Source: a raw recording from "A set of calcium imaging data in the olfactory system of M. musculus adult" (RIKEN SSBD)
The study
In vivo two-photon GCaMP imaging of the adult mouse olfactory system, from sensory neurons to mitral/tufted (M/T) cells. The collection compares activity during nasal airflow (natural breathing, artificial sniffing or continuous flow) and during odors at several dilutions.

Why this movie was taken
It is trial 1 at airflow rate 50 (probably mL/min) in field posterior3, one of a series with repeated trials and rates of 50, 100, 200 and 300. It shows M/T cell dendrites in olfactory bulb glomeruli. GCaMP (variant not recorded) brightens when calcium rises. Both panels show the same 509 x 509 µm field (1.99 µm per pixel). Left: fluorescence in gray, lightly smoothed. Right: dF/F against the mean of 0-9 s, 4 µm blur: black no change, red +30%, yellow +80%, white +150% or more, blue -25%, cyan -50%. 104 frames, 0.429 s apart, 0.0 to 44.2 s. Stimulus times are not recorded; onset near 13 s is inferred from other sampled trials of the series, offset unknown. Each frame is a 3-frame running mean; there is no motion or bleaching correction, detector offset is not subtracted, and sniffs are not resolved (flicker or banding may be aliasing).

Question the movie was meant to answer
Does M/T dendrite fluorescence change during nasal airflow at this rate, and if so where, when and in which direction?

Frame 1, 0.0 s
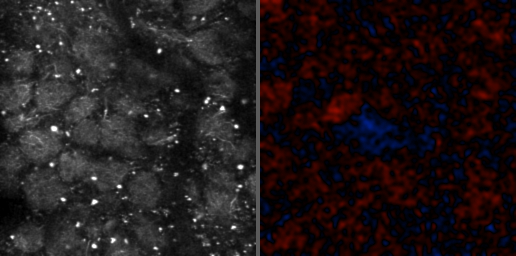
Mitral and tufted cells, the output neurons of the olfactory bulb, are sending their apical dendrites into glomeruli, seen here as rounded, faintly fibrous patches roughly 50 to 100 µm across. Thicker bright strands are probably dendrite trunks entering or crossing the tufts, and the dark lanes are probably vessels or unlabelled tissue between glomeruli. In the mouse, sensory neurons expressing one odorant receptor converge on each glomerulus and excite the tuft with glutamate, while periglomerular and short-axon cells inhibit it. Airflow alone drives sensory axons in about half of all glomeruli, because many sensory neurons also respond to air pressure (reviewed in PMC13116878); GCaMP will show whether the tufts gain or lose calcium.

Airflow has probably not started, and the tufts are near their resting calcium level, with weak GCaMP fluorescence in most glomeruli. Rest is not uniform, though: one central glomerulus sits about 10% above its own 0-9 s mean, while the larger one just below it lies about 5% under. Several lower glomeruli are also about 5% high, on top of a field-wide excess of about 2%. The differences that follow glomerular territories probably reflect spontaneous or breathing-linked activity particular to each glomerulus, though one frame cannot exclude slow drift. The compact bright spots do not stand out in dF/F, so their brightness is not evidence of activity.

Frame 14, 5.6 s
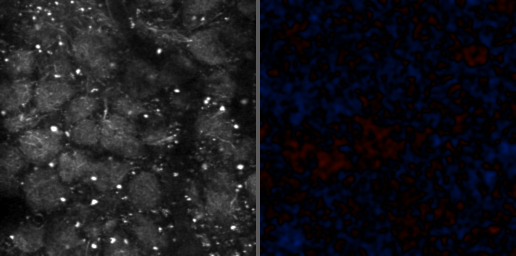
Individual glomeruli gain and lose small amounts of calcium at different times, so before the inferred airflow the M/T tufts are fluctuating around rest rather than responding together. The central glomerulus stays above its mean through 1.7 s, falls below it by 3.9-4.7 s and is nearly back at 5.6 s. Its neighbour begins low and ends slightly high, while one in the lower left rises briefly at 2.6 s and then dips.

These reversals confined to single glomeruli make slow drift, which I left open earlier, a poor explanation for the local patches. The tuft within a glomerulus probably changes as a unit because its sister M/T cells share sensory input and, as known from other work, are coupled by gap junctions and glutamate spillover. Breathing sampled too slowly could contribute. A dip here means less calcium than the glomerulus's own average and is not proof of inhibition. The faint field-wide fall could be bleaching or a shared baseline shift.

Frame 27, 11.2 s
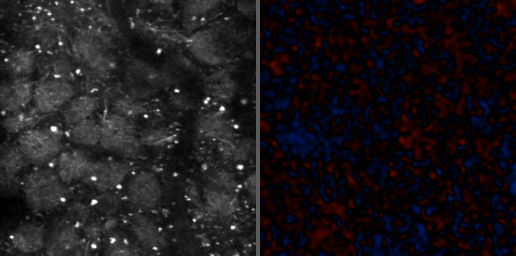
The M/T tufts are still fluctuating one glomerulus or small group at a time, with no sustained shared response before the inferred airflow onset. The central glomerulus dips to about -5% at 7.3 s and rises to about +5% by 8.1-8.6 s, while its larger neighbour just below is briefly high at 6.4 s and back to its mean by 6.9 s. Several glomeruli along the left side go from slightly low at 6.4-7.3 s to modestly high at 8.6-10.3 s, then mostly settle by 11.2 s. The glomerulus just below them, crossed by bright strands, falls below its mean by 9.0 s and stays about 5% low.

Neighbours moving in opposite directions points to separate sensory drive for each glomerulus, probably from spontaneous or breathing-linked input. Lateral inhibition through short-axon and periglomerular cells could contribute, but these signals cannot separate it from weaker excitation. The field-wide fall I noted earlier does not continue, so steady bleaching is an unlikely explanation. The finer mottling after 9 s may partly reflect slight tissue movement. Any airflow response must exceed these small, brief swings.

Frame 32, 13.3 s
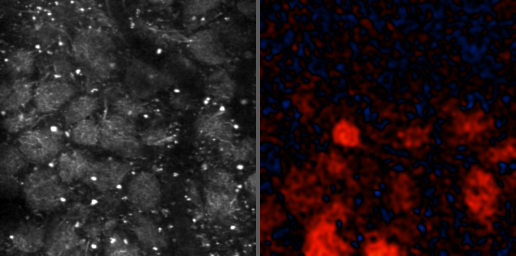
The M/T tufts of many glomeruli gain calcium almost together, the first shared response of the trial and well beyond the earlier swings. Through 12.9 s they only flicker near baseline; by 13.3 s the small central-left glomerulus and two at the bottom edge have risen by roughly 25-30%, and others by 10-20%. Five other trials of this field, at rates from 50 to 300, begin responding in this same frame, so the rise follows the trial's timing and a chance sniff is unlikely. Probably, pressure on the nasal epithelium fires mechanosensitive sensory neurons, whose glutamate depolarises the tufts and opens calcium channels and NMDA receptors. The running mean blurs the onset and understates the rise.

Drive differs between glomeruli: the small central-left one rises strongly as a unit, while the larger one beside it, scanned at the same moment, barely changes. This probably reflects different sensory input, with local inhibition perhaps sharpening the contrast. Glomeruli in the upper part of the field are still flat or slightly low, but if the scan runs downward, they may have been sampled before onset, so they cannot yet be called unresponsive or inhibited.

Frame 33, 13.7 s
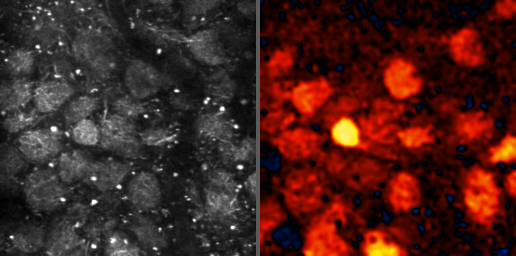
The airflow-timed excitation strengthens and now reaches M/T tufts across the field, but each glomerulus responds at its own level. The small central-left glomerulus climbs from roughly +30% to +100%, enough to brighten it in raw fluorescence, and tufts at the bottom centre and the right edge reach about +75% and +65%. Its larger neighbour gains only about 20%, so it is weakly driven rather than unresponsive. Upper glomeruli that were flat at 13.3 s now reach about +25-40%, supporting sampling before onset, although slower recruitment remains possible.

Signals that rise throughout a tuft and stop near its border fit sister M/T cells sharing one receptor-defined input. The strongest glomeruli probably receive more responsive sensory axons, with recurrent excitation among sister cells and external tufted cells perhaps amplifying the drive.

One lower-left glomerulus falls a few percent below its baseline while its neighbours rise, and a small patch at the left edge does the same. Lateral inhibition through short-axon, periglomerular or granule cells could cause this, but the dips must persist to exceed the earlier fluctuations.

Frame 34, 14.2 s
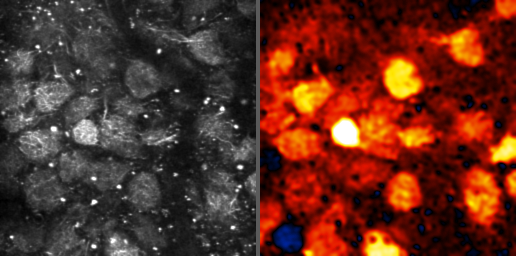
The M/T response is reaching full strength and now splits into widespread excitation and one clear suppression. The small central-left glomerulus passes the +150% top of the scale, tufts at the bottom centre and right edge pass +100%, upper glomeruli roughly double to about +55-85%, and the weakly driven larger neighbour reaches about +50% in patches, perhaps because only some of its dendrites are strongly recruited. Several lower glomeruli rise less. The three-frame running mean turns an abrupt rise into a ramp: undoing it puts most tufts near their full level within about one scan, so sensory drive probably starts almost as a step.

Strands leaving two responding glomeruli also brighten, probably dendrite trunks admitting calcium as spikes travel along them.

The lower-left dip deepens to about -11% and fills a rounded, glomerulus-sized territory, making noise unlikely. Lateral inhibition of these M/T cells is now more plausible, but loss of ongoing sensory input could look the same. The left-edge dip stays at a few percent, still too small to call suppression.

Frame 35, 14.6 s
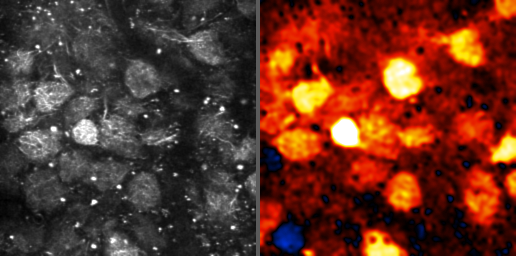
The M/T tufts now diverge in how long they stay active: some hold their calcium while others are already losing it. The round upper-central glomerulus reads about +125%, up from +83%, but with the running mean undone it is already on a plateau. The small central-left one stays beyond the scale. Several lower glomeruli fall instead. One beside the suppressed territory drops from about +35% to +10%, so its drive probably lasted only a scan or so, and the tuft at lower right slips from about +53% to +42%.

Fading sensory drive or feedback inhibition from periglomerular and short-axon cells could end these responses early. The background dims there too, probably from out-of-focus dendrites or aliased breathing, but two other lower glomeruli hold their level, so this cannot be a purely field-wide effect.

The lower-left suppression deepens slightly to about -14%, now outlasting and exceeding the earlier brief dips. The left-edge dip also remains, at only about -3%; whether inhibition or lost input causes either is still open.

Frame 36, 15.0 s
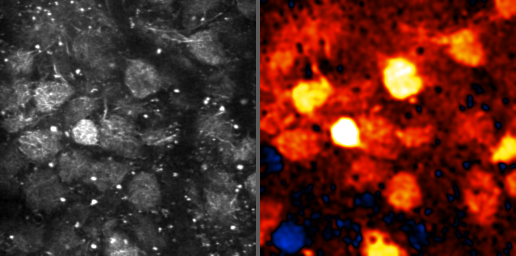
Most M/T tufts have passed their peak and are losing calcium, while a few hold theirs, so the response is narrowing. The weakly driven larger neighbour slips from about +55% to +40%, the glomerulus at left from about +60% to +40%, and the upper-right tuft from about +70% to +52%. The right-edge tuft, among the most strongly driven, also falls, from about +120% to +90%. The round upper-central glomerulus stays near +120-125%; the small central-left one remains beyond the scale, so a change there could be hidden.

Sensory neurons probably fire most at the onset of flow and then adapt, while periglomerular cells may inhibit their terminals and the tufts. Calcium extrusion then outpaces entry. The persistent glomeruli probably keep stronger input; a large initial response is not enough, since the right-edge tuft does not persist.

The lower-left suppression holds near -14%, and the left-edge dip persists. Tissue between lower glomeruli also sinks slightly below baseline, which could reflect broader inhibition, but shared out-of-focus signal or baseline shift could contribute.

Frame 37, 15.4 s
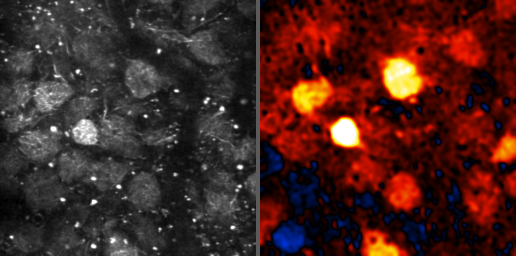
Most M/T tufts are quickly losing calcium while a few keep most of theirs, so the broad onset response is narrowing to a few outputs. The larger central neighbour and the glomerulus at left fall from about +40% to just under +20%, and the upper-right tuft from about +52% to +27%. The right-edge tuft drops as steeply, from about +90% to +56%, although its peak matched that of the round upper-central glomerulus, which slips only to about +115%. The small central-left one stays beyond the scale.

Such a fast fall suggests that sensory drive to these tufts has largely lapsed, probably through receptor adaptation and presynaptic inhibition by periglomerular cells, so GCaMP reports mainly calcium clearance. The end of a sniff would look similar. How long drive lasts is evidently set glomerulus by glomerulus and not simply by how strong the first response was. Tissue between glomeruli also dims, so shared out-of-focus signal probably accounts for part of the loss.

The lower-left suppression holds, and the larger glomerulus above it now dips a few percent below its baseline in patches, perhaps through spreading inhibition.

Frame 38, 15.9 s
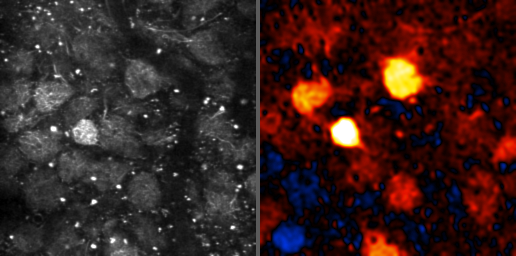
The M/T response keeps narrowing. The upper-right tuft loses more than half its signal in one frame, from about +27% to +10%, the right-edge tuft falls from about +56% to +28%, and the larger central neighbour is nearly back at baseline. The round upper-central glomerulus eases only from about +115% to just under +100%, and the small central-left one remains beyond the scale. If drive had stopped everywhere and calcium were simply being cleared, these glomeruli should lose similar fractions. The unequal loss suggests that the persistent ones still receive sensory input. Slower GCaMP decay at high calcium is a weak alternative, because the right-edge tuft started equally high and still fell fast.

The lower-left suppression holds near -15%, and the larger glomerulus above it now sits below baseline more continuously, at roughly -6%. This strengthens the case for a second suppression, by lateral inhibition or lost tonic input. Shallow dips also appear in dim tissue beneath the upper-central glomerulus. Surround inhibition is possible there, but low baseline fluorescence exaggerates small losses.

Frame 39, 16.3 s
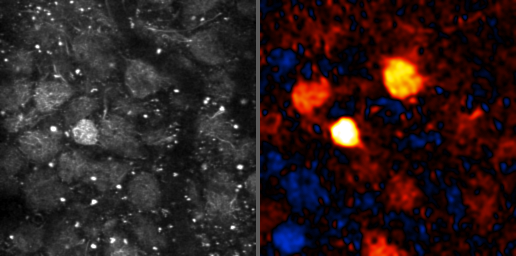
The longest-lasting M/T tufts are now losing calcium too, so even these glomeruli are passing from the onset response into decline. The round upper-central glomerulus drops from just under +100% to about +73%, and the one at upper left of the small central-left glomerulus from about +54% to +38%. The small central-left glomerulus stays near the top of the scale, though its saturated core looks slightly narrower, probably the start of its own fall. The right-edge tuft loses over half its signal, to about +12%, so tufts with similar peaks can end far apart, as expected if each keeps its sensory drive for a different time.

The lower-left suppression holds near -16%, and the one above it is more continuous, near -7%. A dim glomerulus near the upper left also sinks to roughly -7%, and patches beneath the upper-central one dip by a few percent. Their separate territories, beside others still above baseline, make a purely shared baseline fall less likely. Lateral inhibition outlasting the excitation could cause these dips, but so could lost tonic input.

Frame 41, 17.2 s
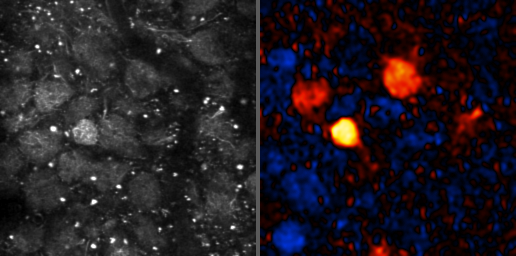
The most persistent M/T tufts are now clearly losing calcium, so the onset response is ending in them too. The small central-left glomerulus drops back onto the scale, to roughly +105-115%, making its fall measurable. The round upper-central one falls steadily from about +73% to +41%, while the one at upper left of the small glomerulus loses only about a third, to +25%. Each glomerulus therefore seems to have its own balance of lingering sensory drive and inhibition.

The strand leaving the small glomerulus toward lower right stays modestly raised after surrounding signal fades, as expected if its dendrite trunks still carry activity.

The lower-left suppression holds near -17%, and the dip above it reaches about -10%. Shallow dips now spread across much of the field, deepest within glomeruli: about -12% in the dim one near the upper left and -7% in the one just above the small central-left glomerulus. Bright spots and dark lanes change by only about 1%, so a shared baseline fall is at most a small part. Broad inhibition or withdrawn tonic input fits better.

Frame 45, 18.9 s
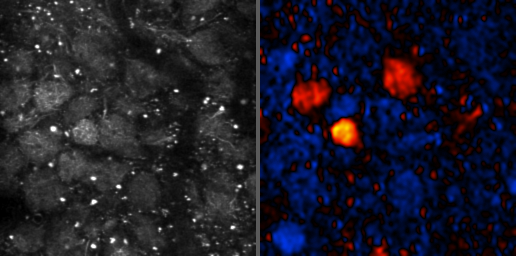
The M/T response is settling into a few glomeruli with different kinetics: two strongly driven tufts keep losing calcium, while a third holds a plateau. From 17.2 to 18.9 s the small central-left glomerulus falls from about +110% to +60%, and the round upper-central one from about +41% to +23%, both gradually. The glomerulus at upper left of the small one stays near +25% throughout. Passive calcium clearance should have lowered it too, so its sensory axons are probably still releasing glutamate, perhaps from slowly adapting neurons during continuing airflow.

The strand leaving the small glomerulus largely fades while its tuft stays bright, so its trunk activity, if that was the source, has probably subsided.

The lower-left suppression holds near -17%. Shallower dips stand out in other territories: about -13% near the upper left, -12% in the glomerulus between the active ones and -8 to -9% above the suppressed one. Bright spots fall only about 1%, and the same glomeruli dip in repeat trials at this rate, so these are probably real reductions. In odor-driven bulbs, M/T suppression nearly always comes with reduced glutamate release (PMC8059884), so lost sensory input is at least as likely here as inhibition of the M/T cells.

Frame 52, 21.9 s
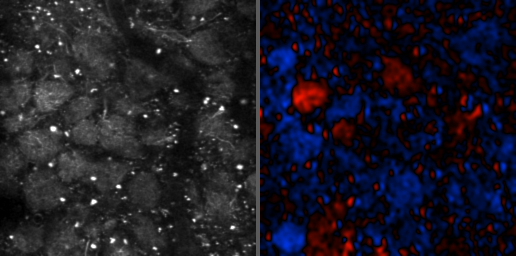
The small central-left glomerulus's M/T tuft abruptly loses most of its remaining calcium, probably because its sustained sensory drive has weakened sharply. It holds near +50% at 19.3-20.2 s, then drops to about +35% at 20.6 s, +18% at 21.0 s and +7% by 21.5 s. Such fast clearance suggests that ongoing input, more than slow GCaMP decay, had been supporting its signal. The round upper-central glomerulus falls over the same period, to about +10%, so input to both may have changed together.

Airflow offset is an unlikely cause: at rates 200 and 300 the same tuft stays high until about 23.5 s, and in the two repeats at this rate it fades more gradually. The upper-left glomerulus also stays above +20% and the lower-left suppression persists near -16%. Adaptation or inhibition particular to the falling tufts is more likely. The surrounding dips ease at 20.6 s, so a baseline fall cannot explain the loss.

Beside the suppressed glomerulus, a bottom glomerulus rises patchily to about +6-9% from 20.2-20.6 s. The same one creeps up in both repeats at this rate, so a focus shift is unlikely; slow rebound or late sensory drive is possible.

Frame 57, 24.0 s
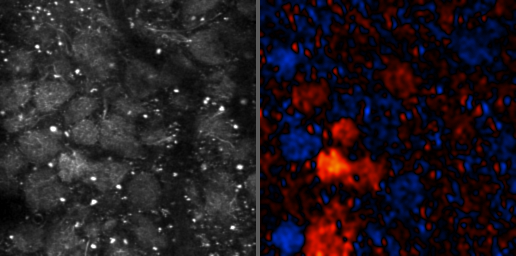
A second, late wave of excitation is recruiting M/T tufts in the lower-left part of the field, about 10 s after the inferred onset. The bottom glomerulus beside the suppressed one keeps gaining calcium, to about +21%. The pair beneath the small central-left glomerulus is near baseline at 22.3 s, rises faintly from 22.7 s, then jumps: its left member reaches roughly +40-45% by 24.0 s, visible in raw fluorescence, and its right one about +14%. A patch at the left edge turns from slightly low to about +7%. In all five other trials examined, at rates from 50 to 300, the pair's left member also jumps between 23 and 25 s, and at 200 and 300 the sustained tufts collapse at the same time. Airflow offset is therefore the likely trigger, through rebound, release from inhibition or the pressure change itself, and a spontaneous burst is unlikely. The slow bottom glomerulus starts earlier, so it probably has another cause.

The small central-left tuft recovers to about +19%, so its drive had weakened rather than ended. Meanwhile the upper-left plateau gives way, falling to about +10-15% by 22.7-23.2 s, probably as its sustained input wanes. The lower-left suppression persists near -15%, so whatever excites its neighbour does not lift it.

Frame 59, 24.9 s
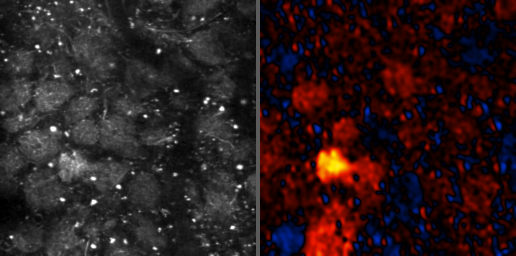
The late excitation is now concentrating in one glomerulus: the left M/T tuft of the pair beneath the small central-left glomerulus gains calcium in each frame, from about +40-45% to +70%. Its right partner reaches about +18% and the bottom glomerulus about +24%, while the small central-left tuft holds near +15-20%. This divergence favours separate sensory drive to each glomerulus over excitation spilling across the pair. The strong tuft probably receives a sustained burst from its own sensory axons, perhaps amplified by external tufted and sister M/T cells; the running mean stretches the climb.

Several suppressed glomeruli lift at the same moment. The strand-crossed one above the pair goes from about -10% to slightly above baseline, the dim one near the upper left from about -11% to -4%, and the left-edge patch climbs to about +15%. The lower-left suppression, flat near -16% until now, begins to ease, to about -10%. Release from inhibition or renewed tonic input after the inferred end of flow could do this. The surrounding tissue also brightens by 2-3%, so shared or out-of-focus signal contributes a little but is too small to explain the larger changes.

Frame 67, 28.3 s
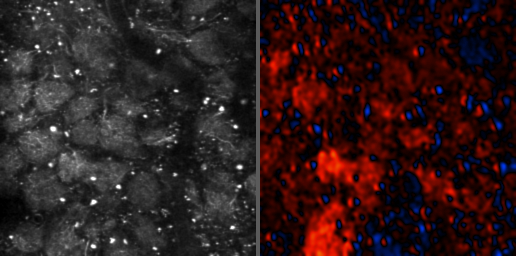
The late burst is fading while the longest-lasting suppression finishes lifting. The left M/T tuft of the pair peaks near +70% at 25.3 s, then steadily loses calcium to about +30%, whereas its right partner holds near +20% and the bottom glomerulus near +28%. Sensory drive to the bursting tuft has probably waned, with calcium clearance and feedback inhibition lowering it. The small central-left tuft also returns almost to baseline after 27.0 s.

The lower-left glomerulus, held down since about 14 s, continues its recovery, from about -10% at 25.3 s to -6% at 26.2 s, and is near baseline from 26.6 s. The same glomerulus is suppressed in all five other trials examined and starts recovering there at about the same time, so its recovery probably follows the end of airflow, through ended inhibition or resumed tonic input. A dip at upper right persists weakly, near -4%, so a shared baseline rise cannot fully explain this.

Near the upper left, a glomerulus moves from about -4% to +20%, while the small one between the earlier responders rises to about +15-19% by 25.3 s and stays there. Their different time courses again favour glomerulus-specific input.

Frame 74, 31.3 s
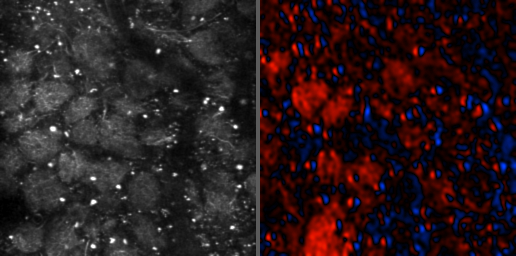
The late activity moves to new glomeruli: two adjoining M/T tufts above the fading pair gain calcium together. The larger one slips from about +16% to +9% by 29.2 s, then reaches about +20% by 30.0 s and holds. Its smaller lower-right neighbour rises from under +10% to about +20%. Their sensory axons probably fired together, perhaps with a breath, though local excitation between them is possible. Repeat trials at this rate show a slower rise of the smaller tuft around this time, so late recovery after airflow may contribute.

Over the same second, the strand-crossed glomerulus just below slips from near baseline to only about -4%, no larger than its swings before airflow. This gives no firm evidence that the newly active tufts inhibit it.

The left tuft of the pair keeps losing calcium, to about +14%, while the bottom glomerulus holds near +23%, so sustained drive probably persists there. The faint upper-right dip lifts to within a few percent of baseline, and the formerly suppressed lower-left glomerulus stays at or slightly above baseline, making its recovery more than momentary.

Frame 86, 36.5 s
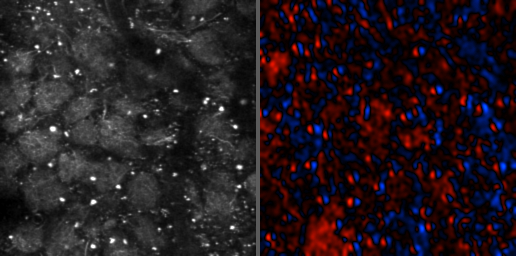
The late activity is subsiding, and most M/T tufts are returning toward rest. The two adjoining tufts lose calcium by 32.6 s, and the larger regains about +17% at 33.9 s, then fades almost to baseline by 36.5 s. The pair below also decays to near baseline, as expected if its sensory burst has ended and calcium is being cleared. The bottom glomerulus slips only to about +15%, and a small one near the left edge stays near +15-20%, so these two probably keep some sensory drive.

The strand-crossed glomerulus rises briefly to about +11% at 34.8-35.2 s and is otherwise within a few percent of baseline, including after its active neighbours have quieted. It therefore does not consistently oppose them, and fluctuating or breathing-linked input of its own fits better than inhibition by them. A faint upper-right dip of about -5% returns from 31.7 s, so its lifting was temporary. The larger central neighbour gains only a patchy signal of under 10%, barely beyond its pre-airflow range.

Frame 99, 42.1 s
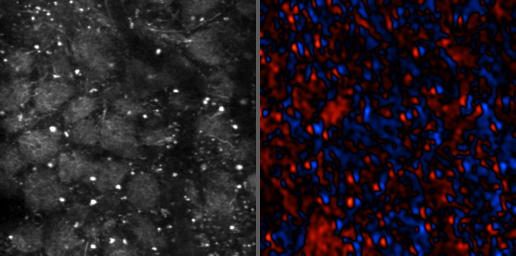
The M/T tufts are back to small, separate fluctuations like those before airflow, apart from one bottom glomerulus that stays near +13%. Its raised calcium has now lasted about 20 s while slowly declining, far longer than GCaMP decay, so its sensory axons are probably still supplying some input, although reduced inhibition could also hold it up.

The small left-edge glomerulus, which I thought was similarly sustained, holds near +15-20% to 40.3 s and then fades. The glomerulus just above the small central-left one rises faintly at 38.2 s, settles, and reaches about +14% at 42.1 s, while the strand-crossed one varies by about 5% around baseline. The formerly suppressed lower-left glomerulus rises briefly to about +14% at 36.9-37.3 s but is about 5% below baseline by 41.2-42.1 s, so its recovery is not stable. Such unsynchronised swings fit local or breathing-linked input.

The larger central neighbour slips slightly below baseline, but much of the surrounding tissue also dims from 40.3 s, so a shared baseline shift may explain it better than inhibition.

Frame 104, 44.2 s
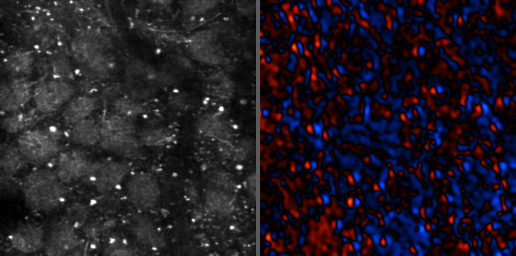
The M/T tufts end the trial near rest, with small fluctuations specific to each glomerulus. The one just above the small central-left glomerulus holds about +14% through 43.3 s, then loses calcium almost to baseline by 44.2 s while its neighbours do not fall in step, so a short burst of its own sensory input probably ended. The strand-crossed glomerulus dips by about 5% around 42.9 s and recovers, and the formerly suppressed lower-left one drifts back near baseline. Only the bottom glomerulus stays clearly raised as a unit, near +10%, probably on persistent sensory drive.

A glomerulus to its right sinks to roughly -5%, and the larger central neighbour is about 5% low from 44.2 s. Much of the surrounding tissue dims slightly with them, so a shared baseline shift is likelier than inhibition.

Overall, the trial shows a brief, widespread excitation near the inferred airflow onset, one clear suppression lasting about 12 s, and a late wave from about 23 s. The five other trials examined share the onset, the suppression and the strongest late response at nearly the same times, so these three follow the stimulus; the smaller later swings cannot be tied to it.

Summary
Mitral and tufted (M/T) cells collect glutamate from sensory axons in glomeruli, each fed by neurons sharing one receptor type, while local interneurons restrain them. GCaMP reports the resulting dendritic calcium. Until 12.9 s, the tufts fluctuated weakly, one glomerulus or small group at a time. From 13.3 s, many gained calcium almost together. By 14.2 s the small central-left glomerulus exceeded +150%, two at the bottom centre and right edge passed +100% and upper ones reached about +55-85%, while one lower-left glomerulus fell, settling near -15%.

Most tufts declined from 15.0 s, probably as sensory neurons adapted and inhibition grew; a few faded over several more seconds, but not simply those with the largest peaks. Several glomeruli then dipped to about -10%. The small central-left tuft lost most of its remaining signal at 20.6-21.5 s. One bottom glomerulus rose slowly from about 20.6 s. From about 23 s a late wave recruited other tufts, one reaching +70% at 25.3 s, and the lower-left suppression lifted between 24.5 and 26.6 s. By 44.2 s nearly all were near rest, with the bottom glomerulus still near +10%.

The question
Yes. M/T dendrite fluorescence changes at this flow rate: it rises in many glomeruli across the field from 13.3 s, strongest around 14.2-15.0 s, and falls in one lower-left glomerulus from 13.7 s to about 26 s. The 0.0 s frame shows weak baseline fluctuations; 14.2 s shows both directions, 16.3 s the narrowing to a few glomeruli with suppression persisting, and 24.9 s late activity. Five other trials of the same field (two at rate 50, one each at 100, 200 and 300) show the same onset, the same suppressed glomerulus and the same strongest late responder at nearly the same times, so these follow the stimulus. At 200 and 300, sustained tufts collapse at about 24 s, so airflow probably ended near then and the late wave is probably an offset response. Dips near -10% within glomeruli exceed the roughly 1% change in bright spots and dark lanes and are probably real. Stimulus times are not recorded and no trial without airflow was seen, so pressure cannot be separated from other effects of the flow.

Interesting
First, the lower-left suppression outlasts most of the excitation, recurs in every trial examined and is deepest at the higher rates (about -17% here, -25% at 300). It could be lateral inhibition or lost tonic input; in odor-driven bulbs, M/T suppression nearly always comes with less glutamate (PMC8059884). I am confident of the dip, not its cause. Imaging sensory axon terminals there, with and without local GABA receptor block, could separate these.

Second, the left tuft of the pair beneath the small central-left glomerulus responds weakly at 14.2 s but strongly at 24.9 s. It jumps at the same time in all six trials, so a spontaneous burst is unlikely and an offset response likely. Trials with varied flow duration and recorded valve times would test whether it moves with the offset.

Third, decay does not follow peak size: the right-edge tuft peaks near +120% yet is almost back by 16.7 s, one at upper left plateaus near +25% until about 22 s, and the small central-left one drops abruptly. At rates 200 and 300 the right-edge and small central-left tufts stay active until about 24 s, so persistence probably depends on flow strength as well as on the receptor. Sensory neurons may adapt at receptor-specific rates, or inhibition may differ; faster imaging of axons and M/T dendrites together could locate the source.

